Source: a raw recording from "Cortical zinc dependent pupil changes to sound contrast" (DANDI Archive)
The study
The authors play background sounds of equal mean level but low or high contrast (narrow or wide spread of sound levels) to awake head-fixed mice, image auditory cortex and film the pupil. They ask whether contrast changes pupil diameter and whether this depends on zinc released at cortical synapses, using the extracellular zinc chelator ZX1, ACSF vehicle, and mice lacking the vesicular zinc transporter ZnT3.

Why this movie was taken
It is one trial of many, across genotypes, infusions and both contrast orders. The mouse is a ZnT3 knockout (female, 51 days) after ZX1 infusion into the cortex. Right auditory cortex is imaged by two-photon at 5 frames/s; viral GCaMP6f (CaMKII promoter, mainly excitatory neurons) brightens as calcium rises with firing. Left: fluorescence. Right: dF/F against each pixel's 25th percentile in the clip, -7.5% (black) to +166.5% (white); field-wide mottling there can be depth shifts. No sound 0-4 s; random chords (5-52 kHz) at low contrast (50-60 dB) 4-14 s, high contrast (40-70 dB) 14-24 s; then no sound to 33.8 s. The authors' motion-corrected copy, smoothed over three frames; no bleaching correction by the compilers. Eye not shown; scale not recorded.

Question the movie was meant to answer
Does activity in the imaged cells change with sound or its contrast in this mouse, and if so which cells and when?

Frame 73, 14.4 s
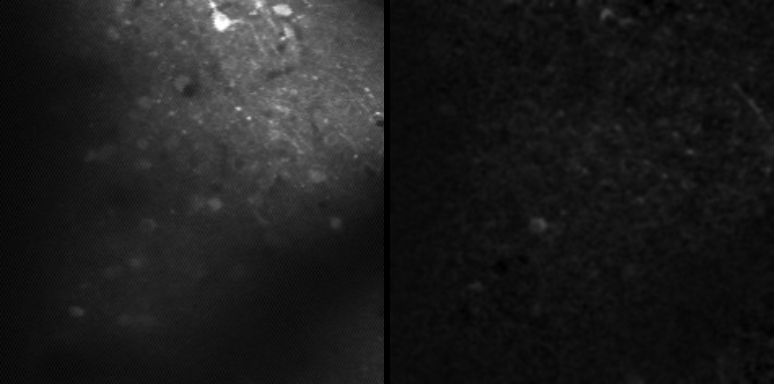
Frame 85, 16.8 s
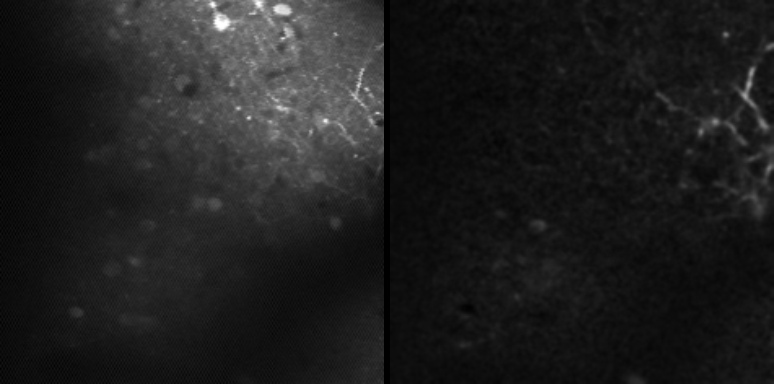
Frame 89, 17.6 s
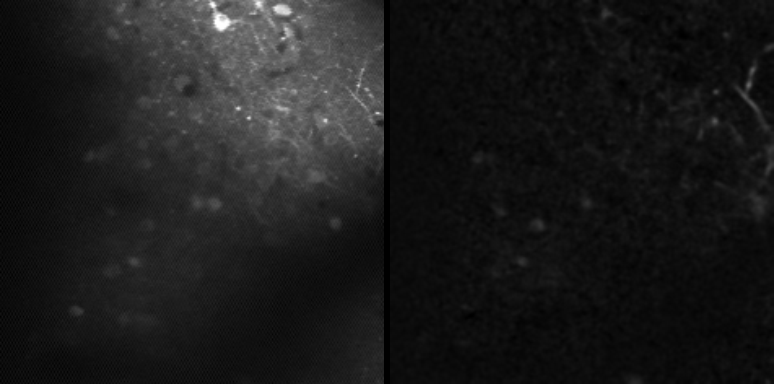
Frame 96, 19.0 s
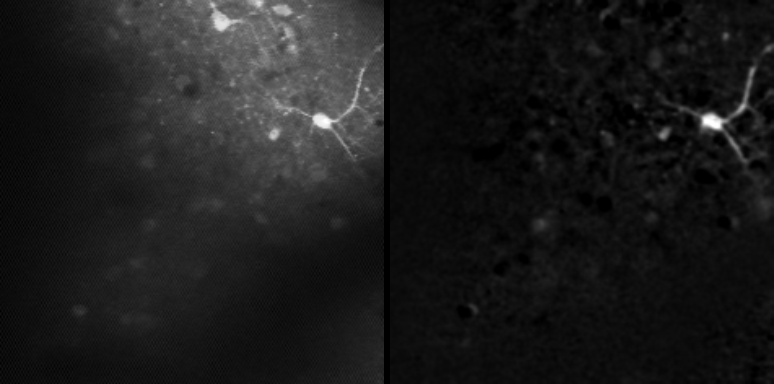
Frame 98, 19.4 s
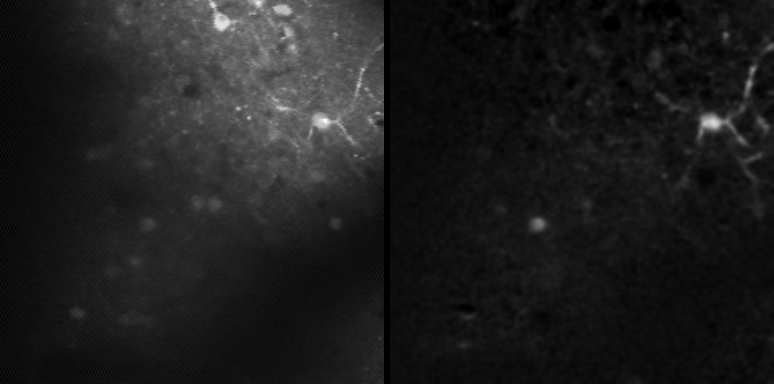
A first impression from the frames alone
A dendrite-like process lights up within half a second of the high-contrast step, recurs through the block and fades after it. Seen: the straight neurite is absent at 12.4-13.8 s and faint but already traceable at 14.4 s. It is clearer at 15.4 s and strong at 16.4-17.2 s. It is lost in the 19 s depth shift and still weak or absent at 20.2-21.2 s. It is strong again at 22.2-24.0 s, then fades through 24.6-26.0 s. The notes date the dendritic event to 15.2-16.8 s and count its lateness against sound; this segment starts earlier. The notes also record the blurred edge body climbing from just after the step. Inference: soma and process may be one partly out-of-focus neuron whose activity follows the high-contrast block, making it one of the best cellular contrast candidates. Arousal follows a similar course, and a faint segment near the same line at 0.0 s shows it may not be exclusive to sound.

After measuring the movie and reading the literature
Nerve branch brightens as sound contrast rises
In one trial from one mouse lacking synaptic zinc, a thin nerve-cell branch began to glow within about half a second of the background sound switching to a wider range of levels, but only one of its two bursts began at the switch and it was silent for about two seconds between them, so the trial cannot show that it was following the sound.

The tests that would settle the claim could not be run: repeat trials of both contrast orders in this mouse, a z-stack, and truly unsmoothed frames. Those that could be run went against the idea that the activity follows the high-contrast block.

What is seen, in one neurite in one trial, is clear. A thin dendrite at the right edge of the bright tissue brightens by 4, 8 and 12% at frames 71-73, just as the sound steps to high contrast, against a baseline SD of 1.2%. Focus does not change until frame 74, and only 0.05% of random nearby lines rise as much. The first reader's refuting condition is therefore not met. The dendrite then has two bouts, peaking near 17.0 and 23.2 s, and returns to baseline by about 27 s.

Three segments behave as one cell: all three pairs correlate at 0.92-0.94, still 0.85-0.88 without neuropil, and none of 1,500 random lines matches. Published branches of single visual-cortex cells agree at about 0.92. The blurred body is not shown to be the soma: its partial correlations are 0.27-0.46, it matches a neighbouring soma as well in raw level, and it stays bright long after sound-off.

The cause is untested. Only one of two bouts starts at the step. The dendrite is silent at 19.6-21.0 s, in focus, while high contrast continues. Circular-shift tests give p=0.08 for the dendrite and 0.34 for the body. Bout onsets across 147 local structures are not enriched at frames 71-73 (3 of 116). Pupil size explains little (r=0.27), although a movement at the step is plausible because the tissue shifts 0.6 s later. Coincidence and triggering are about equally likely.

A separate, field-wide brightening occurs at the step in 3 of 3 low-to-high movies and is not clear in 3 of 3 high-to-low ones. It may help to explain the dendrite's timing. But it is one trial per mouse, order is confounded with mouse and genotype, a first measure separated the orders less well, and high-to-low movies also brighten when sound stops.

Processing is unlikely to have made the finding. The movie is a whole trial, not an excerpt. Three-frame smoothing can advance an onset by at most one frame, 0.2 s, and inversion kept it. Baseline scaling does not affect the left panel used here. The single optical plane does hide parts of the cell, and the depth shift hides frames 75-76.

The nearest paper opened describes transient adaptation to contrast switches in ferret auditory cortex. The source paper could not be read. What remains new is an anecdote.

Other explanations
1) Spontaneous bouts, the first coinciding with the step: about 50%. For: other cells burst without sound at 0, 3 and 26 s; bout 2 has no recorded event; p=0.08; field onsets not enriched at the step; the neurite was picked after looking. Against: start within about 0.4 s of the step, none earlier from 1 to 14 s, and the whole field brightens then. 2) Arousal or movement at the step: about 20%, within the 40% above. For: depth shift begins about 0.6 s after the step; pupil bins rise 75 to 95%. Against slow pupil tracking: r=0.27, neurite near silent at 18-21 s when the pupil is widest. Movement itself was not recorded here. 3) Depth shift: under 5% for the whole finding. It does hide the trace at frames 75-76. 4) Neuropil: the field brightens by 8% at frames 73-74 and may contribute to the first few percent, but the flank-subtracted line beats the random-line null and reaches +60%.

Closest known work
NEAREST OPENED: PMC3133688, contrast gain control in ferret auditory cortex. Same: random chords switching between contrasts, with transient adaptation after the switch (medians 86 and 157 ms). Differs: spikes, sub-second adaptation, no dendrites. Left as new: only a single-trial anecdote of a dendritic bout starting at a step in a ZnT3 knockout. PMC6974354 (opened): sibling dendrites of mouse V1 layer 5 cells correlate at r=0.92, as our segments do; differs in area and cell type. PMC6230796 (opened): contrast gain control in mouse auditory cortex, extracellular; no dendrites in the passages read. PMC5876454 (opened): ZX1 and ZnT3 knockout effects on sound gain in A1. PMC10514716 (opened): zinc and frequency tuning. PMC13326863 (not opened; abstract): movement-related activity in auditory cortex. PMC9295830 (Cody & Tzounopoulos 2022): tried, not in the open collection.

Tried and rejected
Rejected: depth shift as the whole cause; noise for the early onset; neurite belonging to the far-edge neuron (change correlations 0.06 to -0.21); 0.0 s segment as the same neurite; identical neighbouring frames (none). Not supported: slow pupil tracking; sustained block-following; enriched structure onsets at the step. Also not decisive: local structures rising at the step, 21 of 147 here (86th percentile), 78th and 96th in the other low-to-high movies. The first field-brightening measure was weaker for this movie (92nd percentile by mean brightness, while a high-to-low movie reached 94th); the bright-pixel measure in a check separates the orders better but was run second. One survey gave no output.

